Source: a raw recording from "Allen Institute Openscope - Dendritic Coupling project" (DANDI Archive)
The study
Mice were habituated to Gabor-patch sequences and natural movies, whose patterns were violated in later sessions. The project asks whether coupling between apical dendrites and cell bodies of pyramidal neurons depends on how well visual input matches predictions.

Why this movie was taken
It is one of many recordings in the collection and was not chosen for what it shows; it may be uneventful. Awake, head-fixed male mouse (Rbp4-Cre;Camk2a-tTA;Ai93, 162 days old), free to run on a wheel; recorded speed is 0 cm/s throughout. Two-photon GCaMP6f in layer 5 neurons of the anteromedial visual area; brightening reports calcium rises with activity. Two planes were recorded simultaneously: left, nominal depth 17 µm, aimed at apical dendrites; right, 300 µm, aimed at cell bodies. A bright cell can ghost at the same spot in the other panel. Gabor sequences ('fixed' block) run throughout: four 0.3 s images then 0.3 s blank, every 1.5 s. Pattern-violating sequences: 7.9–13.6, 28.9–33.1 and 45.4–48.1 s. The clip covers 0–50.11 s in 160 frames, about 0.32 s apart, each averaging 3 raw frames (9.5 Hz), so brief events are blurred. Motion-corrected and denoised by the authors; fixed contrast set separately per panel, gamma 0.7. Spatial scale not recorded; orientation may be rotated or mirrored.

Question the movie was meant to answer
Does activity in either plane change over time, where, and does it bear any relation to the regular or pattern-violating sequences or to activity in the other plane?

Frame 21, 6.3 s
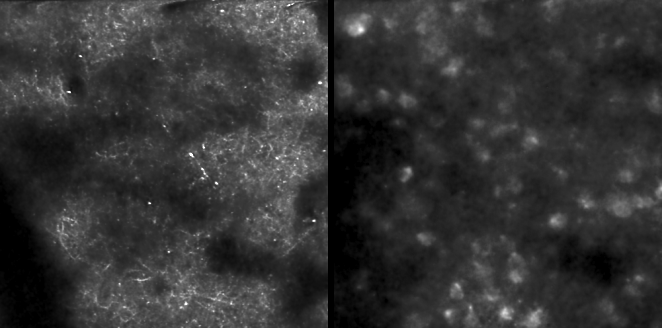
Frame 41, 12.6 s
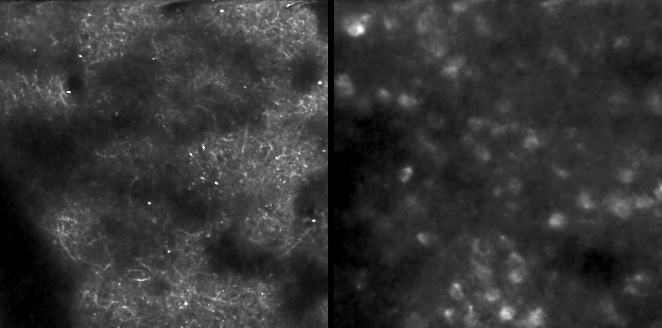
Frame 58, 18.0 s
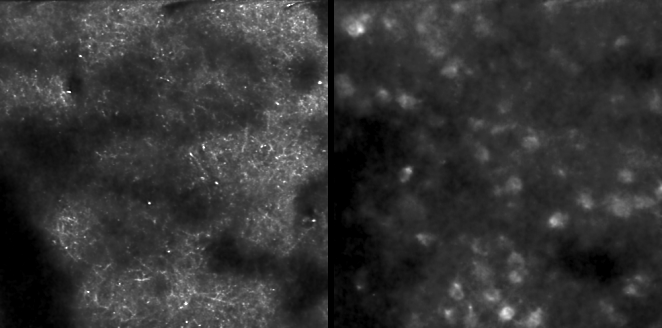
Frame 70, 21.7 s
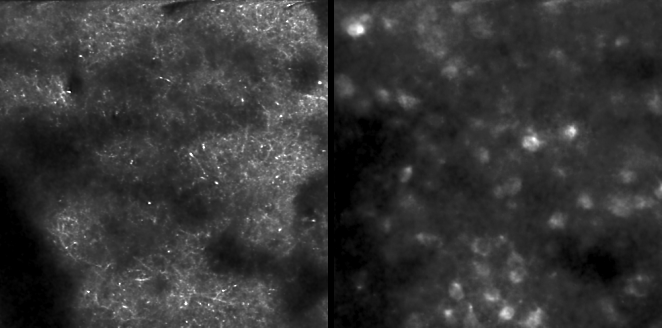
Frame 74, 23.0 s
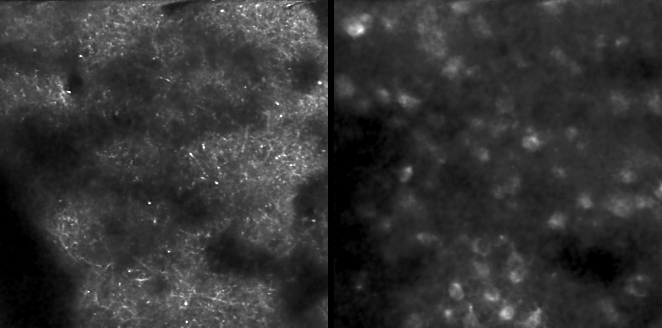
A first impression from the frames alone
One soma's four rises fall at nearly the same phase of the 1.5 s Gabor sequence. The notes time this cell's calcium rises at 8.5, 10.1, 16.1 and 17.6 s. The gaps are about 1.6, 6.0 and 1.5 s, close to 1, 4 and 1 sequence periods, and two of the rises fall inside a violation while two do not. The summary found no phase preference across the population, but that could hide one or a few cells tuned to a single image or position in the sequence. An upper soma peaking at 36.9 and 38.4 s also repeats after one period. The phase match was noticed after the fact among many cells, and a frame covers about a fifth of a cycle, so chance is a serious rival. The cell also skips most cycles.

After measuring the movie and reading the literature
A few brain cells may keep the stimulus beat
One neuron in a mouse visual area lit up four times at nearly the same point of a repeating 1.5-second picture sequence, which could still be luck for that cell, but 10 of 74 cells in five recordings favoured that rhythm where about 4 were expected, as sparse visual responses that skip most repeats would.

The tests that would settle this cell (whole-session trace, stimulus table, per-image responses, eye position) are not in the clip, and one that could be run came out against it: timed by onsets and corrected for the cells searched, its phase match is not significant (p=0.27 over 13 cells, 0.40 over 20).

The observation itself is right. The soma beside the dark gap has four calcium transients, peaking at frames 28, 33, 52 and 57, each over 20 times frame noise, then is quiet for 32 s. Peaks cluster tightly in the 1.5 s sequence (R=0.98; corrected p=0.032-0.047). Averaging three raw frames lends part of that tightness: fitted onsets lie 0.45, 0.72, 0.58 and 0.63 s after sequence start (R=0.92).

Does this kind of cell occur too often? In five Gabor movies, 10 of 74 cells with at least three events have p<0.05 at 1.5 s, against 3.7 under a time-warp null that keeps cells' synchrony (p=0.002). Without this cell it is 9 of 73 (p=0.005), and 12 of 73 by onsets. Among test periods 0.95-2.9 s the mean score is highest at 1.50-1.51 s, and the excess survives leaving out any one movie. It is carried by two of the four other movies, one from another mouse; one is not significant, one shows nothing, and the main movie without this cell is not significant. A natural-movie control shows none, and equal blurring does not abolish the Gabor effect. Locked cells prefer different phases, so pooled power at the sequence rate hardly rises.

The same cell, found by registering the deep planes (0.92), fired three times the day before, onsets at 0.48, 0.36 and 0.74 s. The seven together cluster (p=0.002), but the grouping is after the fact, and 16 matched cells agree only weakly across days (p=0.077).

The plain reading, inferred, is sparse and unreliable image-driven responses. In the predecessor experiment each sequence takes one of four mean orientations and a violation replaces only the fourth image. If that carried over, an orientation-tuned cell driven early to mid sequence would skip most cycles and ignore violations. Intrinsic rhythm and stimulus-driven eye movements remain open. Sparse image responses are established in mouse V1, and the nearest paper, PMC10192216, describes single-ROI sequence responses in a caption. No paper on this dataset was found. I give about 0.85 that a locked minority exists in these recordings, and about 0.5 that this cell belongs to it.

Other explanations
1. Chance, picked after the fact: about 0.45 for this cell. For: onset-based correction fails, 0.27-0.40; peak-based is marginal, 0.032-0.047. Against: locking is in excess in the other movies, and the cell's phases overlap on two days.
2. Intrinsic bursting at about 1.5 s intervals. For: two of this cell's three gaps are one period, and the warp null does not fully keep such intervals apart from stimulus locking. Against: the 6 s gap also fits, and the population score peaks at 1.50-1.51 s, not nearby.
3. Excerpting and averaging. Averaging three raw frames (0.315 s) rounds phases and makes peaks look tighter than onsets (R 0.98 against 0.92), so it did produce part of the apparent precision. It should not create a 1.5 s preference (4.76 frames per period, inference). Choosing a 50 s clip leaves four events, so luck cannot be removed.
4. Motion or focus change: the resting outline differs somewhat between early and late averages. Against: fast, soma-limited rises of 21-52 sd. About 0.02.
5. Eye movements, pupil or arousal driven by the pictures: not excluded; running was zero, no eye data.
6. Violation response: not supported; two of four events are outside violations and the other two violation blocks evoke none.

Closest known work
Nearest: PMC10192216 (opened in part). Same A-B-C-D-gray 1.5 s design; its Fig. 5a caption describes example ROIs responding to the sequences. Same kind of result. It is an earlier dataset, with ROIs selected for reliability over long sessions. What is left as new here is small: cells in area AM, and cells that skip most cycles. That design redraws patch positions each session, so a shared phase across days would not be expected under it.
PMC10860604 (opened in part): same stimulus; violation selectivity (D versus U) in populations and single ROIs over days. The passages read do not report phase of sparse events.
PMC10849505 (opened in part): L2/3, V1, grating sequence ABCD; cells classified by preferred element, sparser after training. Same idea; different layer, area and stimulus.
PMC7018721 (opened in part): V1; in awake mice 1.5% of cells respond to any one natural image; trial-to-trial variability is reported. Fits sparse, unreliable responses; not a sequence task.
PMC7132908 (abstract only): sparse, unreliable V1 responses to threshold stimuli.

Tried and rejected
Went against the reading: onset-based correction for this cell fails (0.27-0.40); main movie without this cell not significant (0.22, 0.15); rec_15984388 none and rec_15985174 not significant; the main movie's own best test period is 1.28 s, not 1.5 s; this cell's whole trace averaged by phase is not significant on either day (0.27, 0.107); its three events the day before p=0.18, matched cells across days p=0.077; no ROI-wide rise in power at 0.667 Hz (0.98-1.17 of neighbours); pooled phase concentration low, R=0.12-0.23.
Controls: turning 25% of cells into phase-locked ones raises the count at p<0.05 from 10 to a median of 19, so the test detects locking. The natural-movie recording shows no excess; Gabor movies blurred by the same 3-frame mean still do (9 of 47, null 2.4, p=0.003), so its smoothing does not explain the absence. It is one movie with 19 cells.
The 5.6 sd figure of the period scan uses correlated neighbouring periods and is descriptive only; the warp null is the test.
Six days earlier the presumed location is silent, but registration was weaker (0.62 against 0.92). No clear matching ghost in the superficial plane on the main day.

